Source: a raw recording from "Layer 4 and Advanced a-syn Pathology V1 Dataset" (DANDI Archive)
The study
Alpha-synuclein preformed fibrils, which seed Lewy-like aggregates, were injected into mouse primary visual cortex (V1), and neuronal calcium was imaged there in living mice: layer 4 at 3-6 months after injection, and another mouse line at a later stage.

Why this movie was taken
It is one of many runs collected to follow V1 activity after injection; nobody picked it for what it shows. It is a spontaneous run (spont01) from live Scnn1a-Cre:GCaMP8s mouse 1271, 6 months after injection; the file does not say whether this mouse got fibrils or was a control. Two-photon imaging of GCaMP8s, mainly in layer 4 excitatory neurons; it brightens when they fire and does not label aggregates. Left: fluorescence, fixed contrast. Right: same field, dF/F against each pixel's 30th percentile in the clip, 0% black to +90% white; speckle is noise, embossed edges are tissue motion. Excerpt of raw frames 781-1380 of 3000 at 10 Hz, 4 averaged per frame, so 150 frames over 0-59.6 s of clip time; brief events are blurred. Rigidly aligned (largest shift 1 px), smoothed. No bleaching correction. Scale not recorded; view may be rotated or mirrored.

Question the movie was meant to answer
Without a designated visual stimulus, which cells in this field change in brightness, when, and how are the changes arranged in space and time?

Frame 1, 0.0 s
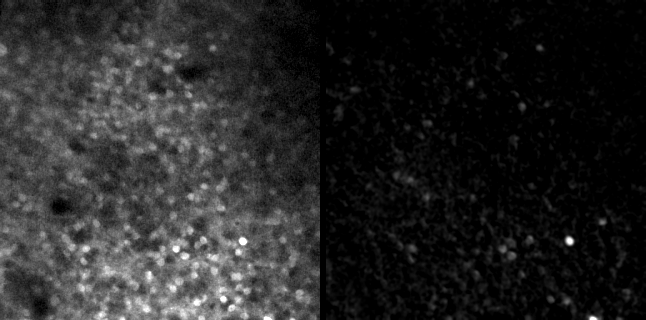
These are excitatory neurons of mouse primary visual cortex, mostly in layer 4, where thalamic visual input meets dense recurrent connections between neighbouring cells. When one fires, calcium enters through voltage-gated channels and binds GCaMP8s, which brightens and then dims as the calcium is cleared. With no designated stimulus, firing should reflect thalamic drive, local recurrence and arousal, so the run asks whether cells act singly, in small groups or as a population. Alpha-synuclein aggregates could alter that balance by impairing synapses, but this mouse's treatment is unknown and aggregates are unlabelled, so one recording cannot show such an effect.

The network begins mostly quiet, with sparse activity: one soma in the densely labelled, brighter part of the tissue is far above its own baseline, another is strongly raised at the field's edge, and a handful, including a small group near the first, are only weakly raised. Many other somata look bright in fluorescence yet show little dF/F, so their brightness probably reflects expression, resting calcium or focus rather than current firing. The haze between somata is probably neuropil, meaning dendrites and axons, plus out-of-focus cells. The dark, unlabelled gaps are probably blood vessels, and the dim flank may be less well labelled or lie under a vessel.

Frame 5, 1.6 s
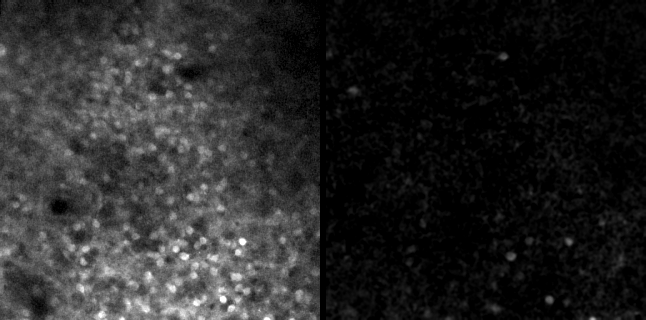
The most active neuron is recovering from a burst: its GCaMP8s signal falls step by step over 1.6 s, with no new rise, to well under half its starting level. The cell has probably stopped or slowed its firing while calcium is pumped out and leaves the sensor. Because the fall takes longer than GCaMP8s usually needs after brief firing, a few trailing spikes may have slowed it. The raised soma at the field's edge also dims late, but small tissue motion could contribute there.

Other neurons follow their own timing. In the weakly raised group, one soma fades while its immediate neighbour stays raised; a third peaks near 1.2 s and drops, and a soma farther off rises by 0.8 s and fades. Two more, one in the dense region and one far across the field, end higher than they began. Neighbours therefore do not rise and fall together here, and nothing spreads between them, which fits sparse, mostly independent firing rather than a population event.

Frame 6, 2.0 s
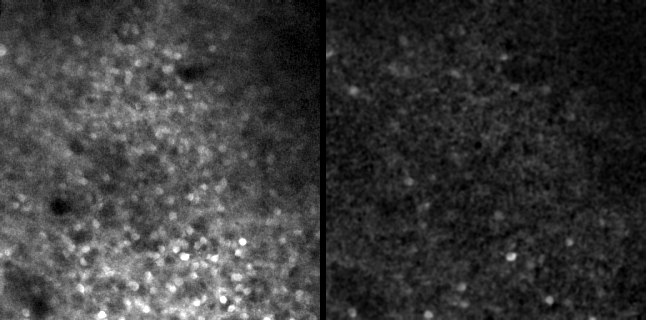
The network has shifted from isolated firing to a weak, shared rise in activity. Within one 0.4 s step, signal lifts across the labelled tissue, between somata as well as in them, so many axons and dendrites have probably taken up calcium together. Thalamic input, recurrent excitation or an arousal change could drive this. The step is about 12–16% over the well-labelled tissue and 9–10% in the dim flank, so it scales roughly with local brightness, which argues against a fixed detector offset. A brief change in excitation or gain would scale in a similar way, and slight axial movement could contribute, so a neural origin is likely but not shown.

Cells join unequally. An already raised soma in the dense region brightens sharply, probably with new spikes, while its close neighbour fades. Several scattered somata, quiet a moment ago, also rise, two near the edge of the dense region and one far from it; others dim or barely change. They rise in the same time bin, so no spread is resolved. The earlier independent-firing description thus fits only the first 1.6 s.

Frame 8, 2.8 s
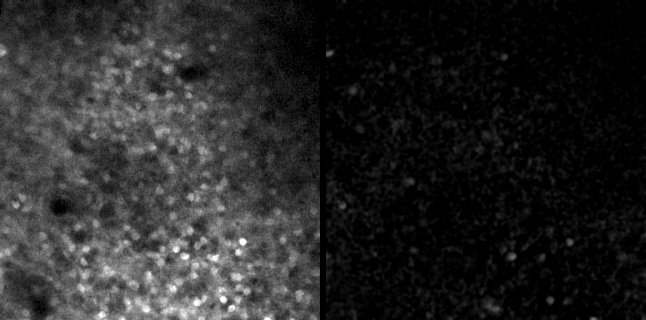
The shared rise ends as quickly as it came: between-soma dF/F drops sharply by 2.4 s and by 2.8 s is mostly at or below baseline, where the display floor hides any further dip. This looks like a brief, weak pulse of input or recurrent activity rather than a lasting change of state, with calcium cleared once firing subsides. Slight axial movement remains possible, because somata and the tissue between them fell together.

Individual neurons recover at different rates. The strongest soma dims in two steps but remains raised, consistent with calcium clearing after a larger burst. Two weaker somata, one just beyond the dense region, fade to near background within 0.4 s, while one near the dense region's edge outlasts the pulse. By 2.8 s a few others are weakly raised, including one beside a fading soma and one far across the field. Activity is therefore sparse and scattered again, with no visible spread.

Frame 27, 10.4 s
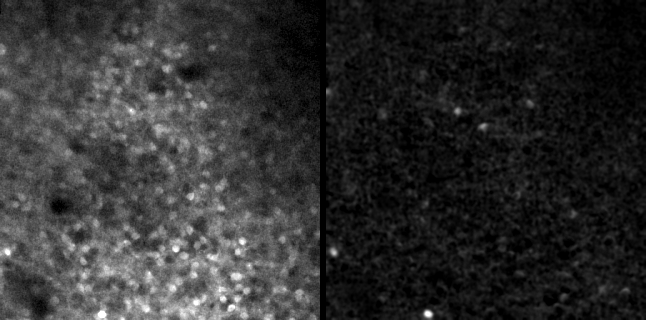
The network passes through a quiet spell and then recruits a different small set of neurons. By 4.0 s the earlier active cells in the dense region have returned to near baseline, so their bursts were not sustained; one soma in the dim flank is raised, then fades by 5.2 s. Between 6.4 and 8.0 s a soma at the field's edge brightens, and it stays raised through 9.2 s and is stronger still at 10.4 s, which suggests repeated firing because GCaMP8s would otherwise decay. A soma in the upper labelled tissue is weakly raised from 8.0 s and stronger by 10.4 s, when a nearby cell and another distant edge soma are also clearly active. This scattered set probably reflects separate inputs or local coupling; no wave links its members.

Between-soma signal flickers over single 0.4 s steps rather than drifting: it is low at 4.0 and 5.2 s, raised at 6.4 s, strongest at 8.4 s, low again at 9.2 s and raised at 10.4 s. The 2.0 s pulse therefore was not unique: shared drive may fluctuate repeatedly, although embossed edges, clearest around 6.4–8.4 s, show that tissue motion contributes.

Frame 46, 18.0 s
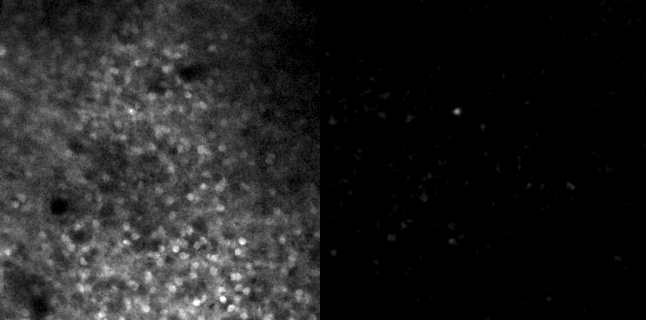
The small active group breaks up, leaving one neuron in the upper labelled tissue persistently raised. Already elevated from 8.0 s, this soma weakens at 12.8 s, strengthens by 14.4 s and remains the clearest signal at 18.0 s. GCaMP8s would normally decay well within that time, so the cell is probably firing repeatedly. Slow calcium clearance fits less well with the partial recovery, though a small focus change could contribute.

Its partners do not share this persistence. The nearby soma drops sharply by 11.6 s and is then only faintly raised; one edge soma collapses over the same step and is gone by 15.6 s, while the other fades more gradually. A cell across the upper tissue peaks around 12.8 s, then subsides. Their joint activity at 10.4 s was thus a brief overlap, not a lasting ensemble.

Between-soma signal comes and goes in short episodes: raised at 11.6 s, again at 14.0, 15.2 and 16.4–16.8 s, and almost absent at 13.6, 16.0 and 18.0 s. The persistent cell dims at the first two of those lows but stays above baseline, and it is strong at the third, so its activity is not simply following this shared fluctuation.

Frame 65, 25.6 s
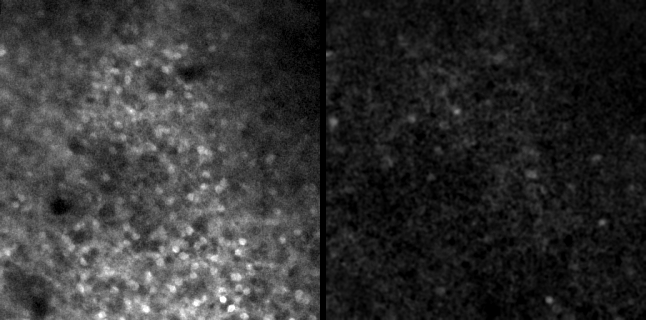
The network hands activity from cell to cell while the tissue between them flickers repeatedly. The persistent neuron weakens from 18.4 to 23.6 s, then brightens again at 24.4 s. Passive clearance cannot explain that rebound, so renewed firing is likely. Meanwhile a soma on the dim flank switches on at 18.4 s and peaks around 20.8 s. Two other flank somata appear together at 19.6 s, weaken, and peak again at 22.8–23.2 s; one in the dense region peaks at about the same time. An edge soma is strongest at 23.6–24.4 s. Several mid-field somata then brighten at 24.4–24.8 s as the persistent neuron rebounds, so the staggered, cell-specific firing of the earlier seconds gives way to a brief shared onset that common input could produce.

Between-soma signal dips at 21.6 s, jumps across the field at 22.8 s, lingers on one side at 23.2 s, is almost gone by 23.6 s, and returns at 24.4 s and again at 25.6 s. These are separate short episodes rather than one slow expansion. Axons and dendrites may be taking up calcium as arousal or thalamic drive changes, though slight tilt, focus or brightness change could contribute. Several active somata fade as the background climbs to its 25.6 s level, so the two signals are partly separate.

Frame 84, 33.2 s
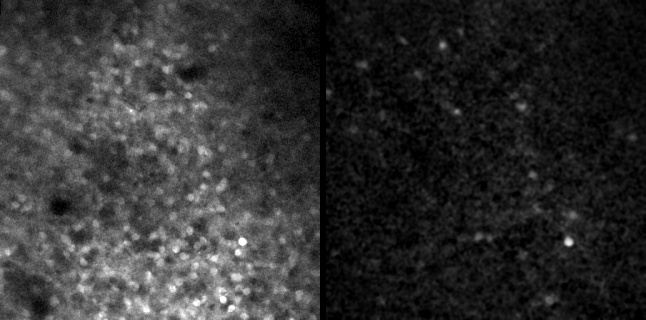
The network falls quiet and then recruits its clearest co-active set of cells so far. By 26.8 s the broad rise between somata has collapsed, and the upper-tissue neuron still raised at 25.6 s has dropped near baseline. One soma at the edge of the dense region is raised at 28.0 s while most others are quiet.

A group of upper somata then comes up together by 28.8–29.2 s, with one at the far edge. They dim at 29.6–30.0 s, when between-soma signal falls below its usual level across the field, and are back at 30.4 s as that signal rebounds by roughly 20% in one step. Their repeated overlap suggests shared input or recurrent coupling, stronger evidence for a transient ensemble than earlier overlaps, though a brightness or focus change probably exaggerates the dip and no spread is resolved. A distant soma in the dense region joins by 30.8 s and reaches the display ceiling by 31.2 s. Recovery is unequal: one upper soma fades by 32.0 s and the strongest is down by about half by 33.2 s. The dense-region soma dims to 32.8 s and climbs again by 33.2 s, so it is probably firing anew. The earlier upper-tissue neuron reappears at 33.2 s, so it fires intermittently rather than continuously.

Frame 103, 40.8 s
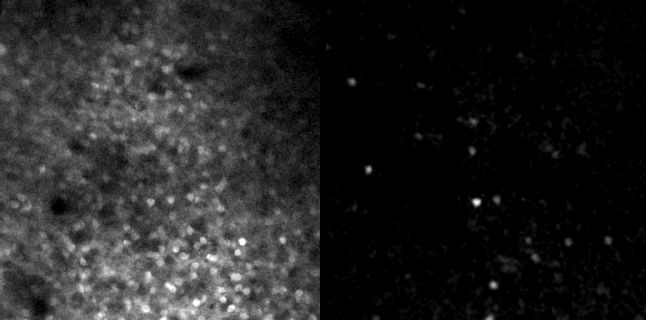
The network replaces one dominant neuron with a new scattered co-active set. The dense-region soma reaches the display ceiling by 34.0 s and holds there through 36.0 s, probably by sustained firing, while between-soma signal rises broadly at 35.2–35.6 s and collapses by 36.4 s. It then dims, apart from a brief rebound at 37.6 s, and the upper somata fade, as expected when firing wanes and calcium clears.

A mid-field soma starts at 36.0 s, together with a weaker neighbour that soon drops out. At 37.6 s it strengthens in the same 0.4 s bin as several widely separated cells: one above it, two in the dense region, and one far across the field on the side away from the dim flank. Between-soma signal rises with them, so a common input is plausible, or recurrent excitation that spreads faster than the bins resolve. The mid-field soma, the one above it and the main new dense-region soma peak around 39.6 s, probably with repeated spikes, and a second cell joins the distant one. By 40.8 s the first three are dimmer, the distant pair stays raised, and another neighbour of the mid-field soma, up sharply at 40.4 s, is already fading. Between-soma signal comes and goes, raised at 37.6, 39.2 and 40.0 s and low between, while these somata stay bright, so once started the ensemble does not depend on a continuing broad rise.

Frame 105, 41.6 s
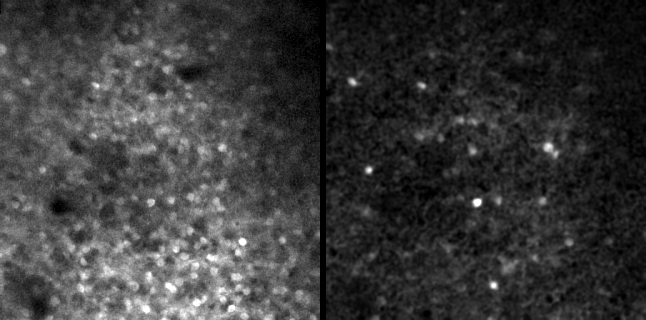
The network enters another shared rise, and this time a sparse set of neurons fires as it builds. Between-soma signal climbs in two steps from almost nothing, by some 13–20% across the field and nearly as much in the dim, poorly labelled flank, so axons and dendrites are probably taking up calcium together. Arousal, thalamic input or recurrent excitation could drive it, though so even a rise could include a focus or brightness change.

Cells join selectively. Two adjacent somata near the edge of the labelled tissue, barely raised at 40.8 s, brighten together and most sharply by 41.6 s, as local coupling, common input or overlapping light could produce. An upper soma rises in both steps, and another cell appears beside the mid-field group at 41.2 s. The dominant mid-field soma regains strength by 41.6 s and the dense-region soma brightens by 41.2 s, suggesting renewed spikes rather than the simple decline seen at 40.8 s. Meanwhile two weaker somata fade against the rising background, so a uniform brightness change cannot explain everything. No spread is resolved.

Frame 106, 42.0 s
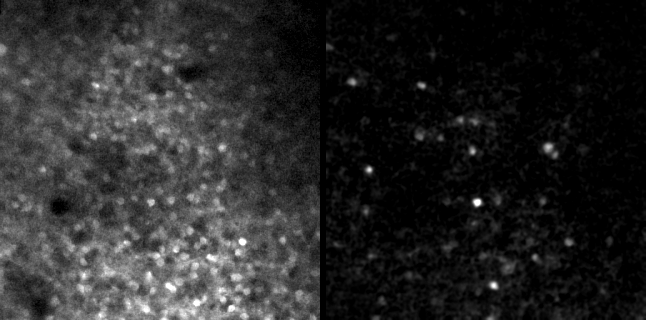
The shared rise ends within 0.4 s while the sparse set of active neurons mostly outlasts it. Between-soma dF/F drops to or below baseline across most of the field, leaving faint residue mainly in the densely labelled region. Axons and dendrites probably lost their common drive and cleared a small calcium load, which GCaMP8s is fast enough to follow, but so abrupt a fieldwide fall could also include a slight focus or brightness change.

The somata separate by how well they hold up. The mid-field soma stays at the display ceiling, so any change in it is hidden, while the soma above it and one in the dense region hold their signal as the background falls, consistent with continued spikes or larger calcium loads. The adjacent pair dims together, as expected if their brief joint firing has waned. The mid-field soma's neighbour and another cell at the same level fade most. No cell is clearly newly recruited.

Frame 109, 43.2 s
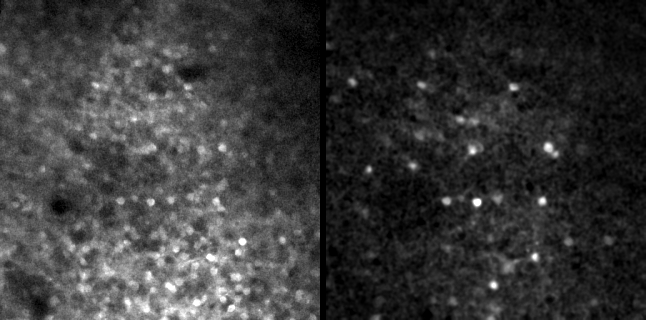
The network dips further, then recruits more neurons as a new shared rise begins. Between-soma dF/F is almost absent at 42.4 s and returns across the field by 42.8 s, so shared input to axons and dendrites is again plausible, though the fieldwide step could include a slight focus or brightness change.

Recruitment is staggered. A soma level with the dominant mid-field cell strengthens by 42.4 s, while the background is still falling, and brightens sharply by 42.8 s; it probably began firing before the shared rise. One farther to the side appears at 42.8 s, and a soma near the dense region brightens over two steps. By 43.2 s another level with the dominant cell and one beside an upper vessel-like gap join. The adjacent pair rebounds, so its joint firing had paused rather than ended. A dense-region soma likewise dips at 42.4 s but is back near the display ceiling by 43.2 s, so it too has resumed firing. Fine branches near several active somata are probably calcium-filled dendrites. No consistent spread links the onsets.

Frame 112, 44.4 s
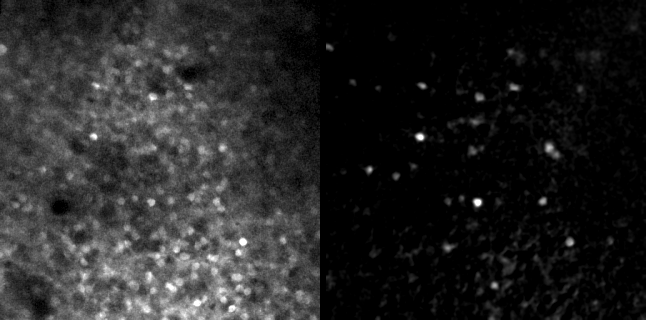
The network turns over its active set as the shared rise collapses: new neurons start firing while several earlier ones fall away. At 43.6 s three upper and mid-field somata brighten in the same time bin. One strengthens to the display ceiling by 44.0 s and holds there, probably through a burst of spikes; another peaks at 44.0 s and then dims, and the third weakens by 44.4 s, suggesting briefer firing. A soma at the edge of the dense region builds more gradually through 44.0 s. These onsets are scattered, with no resolved spread.

Meanwhile one dense-region soma drops sharply by 43.6 s and another fades more slowly, while the dominant mid-field cell stays at the ceiling as its neighbours weaken. Between-soma dF/F is nearly gone by 44.4 s, so selective firing again outlasts the shared signal. Embossed texture marks tissue motion from 43.6 s, which may exaggerate the abrupt losses but cannot easily explain the compact new somata, also bright in raw fluorescence.

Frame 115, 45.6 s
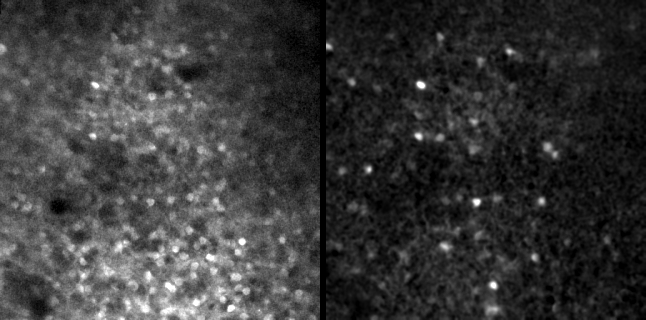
The network starts another shared rise while its active set keeps changing. Between-soma dF/F returns weakly at the lower side by 44.8 s, then across most of the field by 45.2–45.6 s. This slower build fits gradually increasing shared input to axons and dendrites, though a slight focus change could also contribute, and one faint early patch is not enough to call it a wave.

The cells do not simply follow it. An upper soma starts brightening while the background is still low and reaches the display ceiling, probably by repeated spiking, while the neuron that joined at 43.6–44.0 s and held at the ceiling begins to dim, so its burst is probably waning. A soma beside that neuron is clear by 45.6 s. Two dense-region somata strengthen as another there drops to near baseline; that cell stays bright in raw fluorescence, consistent with high resting signal. Two upper somata fade against the rising background, whereas the mid-field cell remains near the ceiling and the adjacent pair persists.

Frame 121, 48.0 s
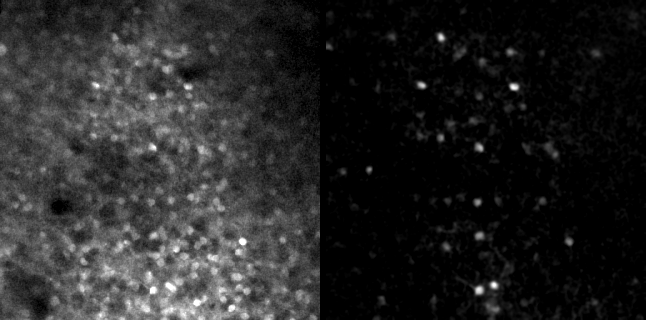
The network turns over its leading neurons while its shared signal wavers. Between-soma dF/F holds through 46.4 s, sinks, returns briefly at 47.6 s and nearly vanishes by 48.0 s, so common drive to axons and dendrites may be fluctuating; a slight focus change could sharpen that last fall.

New cells start at different times. A soma below the dominant mid-field cell builds to a peak at 46.4 s, then dims slowly. An upper soma near the vessel-like gap brightens by 46.4 s and stays strong, while one at the upper margin strengthens by 46.8 s and holds, both suggesting repeated spikes. A mid-field soma peaks at 47.6 s. Last, a dense-region soma briefly raised at 46.0 s jumps at 47.6 s and is stronger still as the background collapses, with fine processes nearby that are probably calcium-filled dendrites.

The mid-field cell, prominent for about 10 s, wanes from 46.8 s. The neuron that joined at 43.6 s fades before its neighbour, and the adjacent pair dims. These staggered changes favour cell-specific firing; no spread is resolved.

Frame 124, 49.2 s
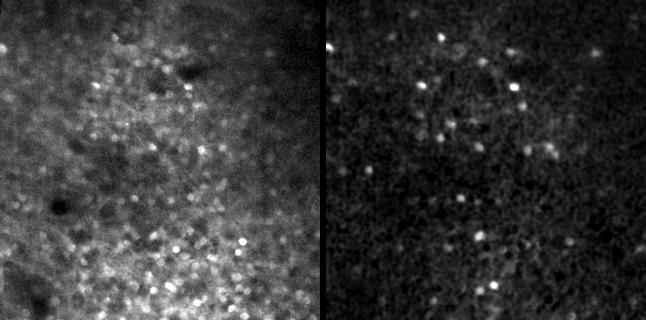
The network starts another shared rise, with selective recruitment already under way. Between-soma dF/F stays near baseline through 48.4 s, then lifts across most of the field by 48.8 s and slightly further by 49.2 s. Axons and dendrites may be taking up calcium under common drive, though a slight focus change could contribute.

Two somata, one below the strong cell near the upper vessel-like gap and one beside the adjacent pair, strengthen at 48.4 s, before the background climbs, so both probably began firing ahead of it. The pair rebounds too. A mid-field soma appears abruptly at 48.8 s as its close neighbour fades, while the edge soma rises over two steps to 49.2 s.

Of two neighbouring dense-region somata, one drops sharply by 48.4 s and the other persists, so their firing has separated. The mid-field soma that peaked at 47.6 s also weakens. Three upper somata remain strong, which favours sustained spiking. No spread is resolved.

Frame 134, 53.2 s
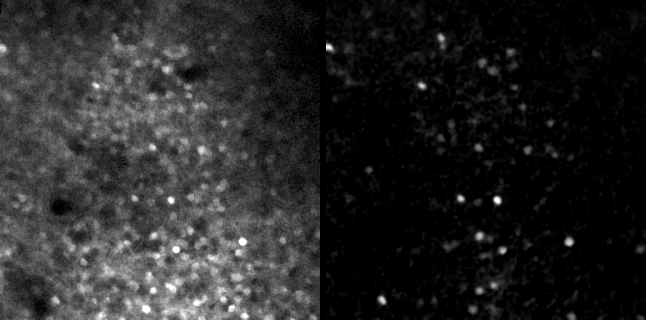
The network sustains shared drive for about 3 s while turning over its leading cells, then loses the shared signal. Between-soma dF/F dips slightly at 50.4 s, is broadly raised at 51.2–52.4 s and is almost gone by 53.2 s. A slight focus or brightness change could add to that fall.

A mid-field soma quiet at 49.2 s is at the display ceiling by 50.0 s, and a neighbour already raised strengthens with it. Both stay bright through 53.2 s, so they are probably firing repeatedly under common input or local coupling. A dense-region soma builds by 52.0 s and holds. One at the field's lower edge peaks near 51.2 s, then fades, and another far across the dense tissue is clear only at 53.2 s, against the falling background.

The strong cell near the upper vessel-like gap dims by 51.2 s, so its burst has probably waned, and the adjacent pair weakens. Two neighbouring dense-region somata swap dominance by 50.4 s. The scattered timing again favours cell-specific firing; no spread is resolved.

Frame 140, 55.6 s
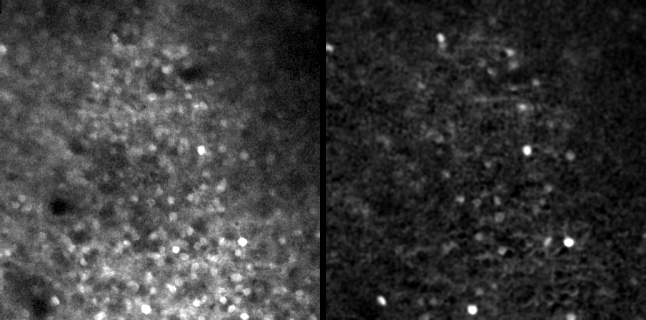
The network hands its lead from the mid-field pair to three widely separated neurons. The pair dims steadily from about 53.6 s and is only weakly raised by 55.6 s; this gradual, joint decline fits waning firing and calcium clearance, and the shared input or coupling suggested earlier probably no longer drives them.

The new leaders start at different times. A soma at the field's lower edge builds from 54.0 s to the display ceiling by about 54.8 s, probably through repeated spikes. A neuron above the pair jumps there within one step at 54.8 s and holds, as expected of an abrupt burst. A dense-region soma fades until 54.4 s, then rebounds sharply at 55.6 s, so it fired anew; its neighbour had brightened separately at 54.8 s.

Between-soma dF/F returns at 53.6 s, sinks by 55.2 s and rises again at 55.6 s, when embossed texture shows tissue motion. Motion could exaggerate that last rise, but not easily a compact soma also brighter in raw fluorescence. No spread is resolved.

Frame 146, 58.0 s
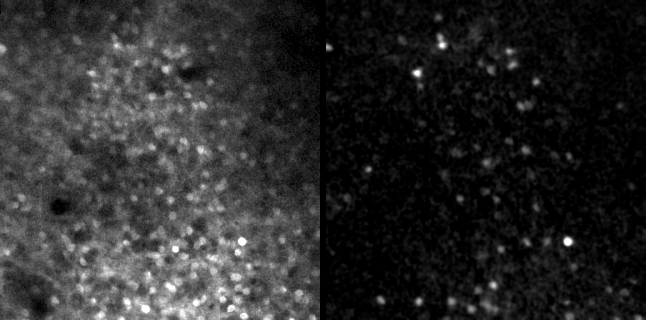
The network turns over most of its leaders again, in three staggered steps, while one neuron keeps firing. The neuron above the former pair fades from 56.0 s to a weak residue, so its abrupt burst was brief, and a lower-edge soma dims more gradually from 56.4 s. One dense-region soma stays at the display ceiling throughout, probably through repeated spikes.

At 56.4 s, with between-soma dF/F modest, another dense-region soma and one near the lower edge brighten sharply, then decay over the next 1–2 s, as expected when a short burst ends and calcium clears. A third dense-region soma follows at 57.2 s. Two upper somata jump together at 57.6 s and hold, suggesting common input or coupling; their shared onset is only one event and spans a 0.4 s bin.

Between-soma signal rises from 56.8 s and is nearly gone by 58.0 s, perhaps helped by a slight focus change. The two upper somata outlast it, so they are not simply following shared drive. No spread is resolved.

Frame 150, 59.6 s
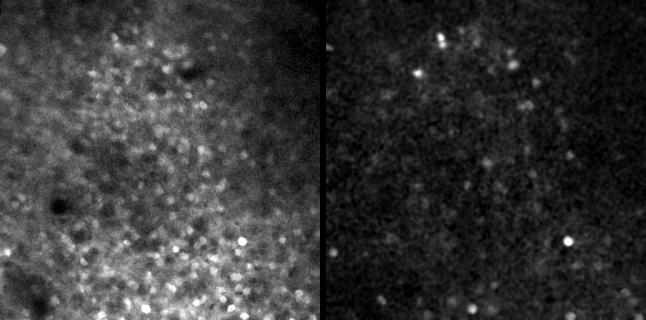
The network falls nearly silent between its cells, then starts another shared rise as neighbouring neurons swap dominance. Between-soma dF/F is almost absent at 58.4–58.8 s and returns across most of the field by 59.2–59.6 s, so common drive to axons and dendrites is again plausible, with focus or brightness change possible.

The two upper somata that jumped together at 57.6 s now separate: one stays strong, while the other dims by 58.8 s and its touching neighbour strengthens past it by 59.6 s. Their shared onset thus did not become a lasting partnership. A soma at the field's edge appears faintly at 58.8 s, before the background rises, and one near the lower edge strengthens by 59.6 s, while several weaker somata fade. The dense-region soma stays at the display ceiling, probably by repeated spiking.

Across the clip, scattered, changing sets of neurons fire on top of recurring weak shared rises, with no resolved wave. Without known treatment, none of this can be tied to alpha-synuclein.

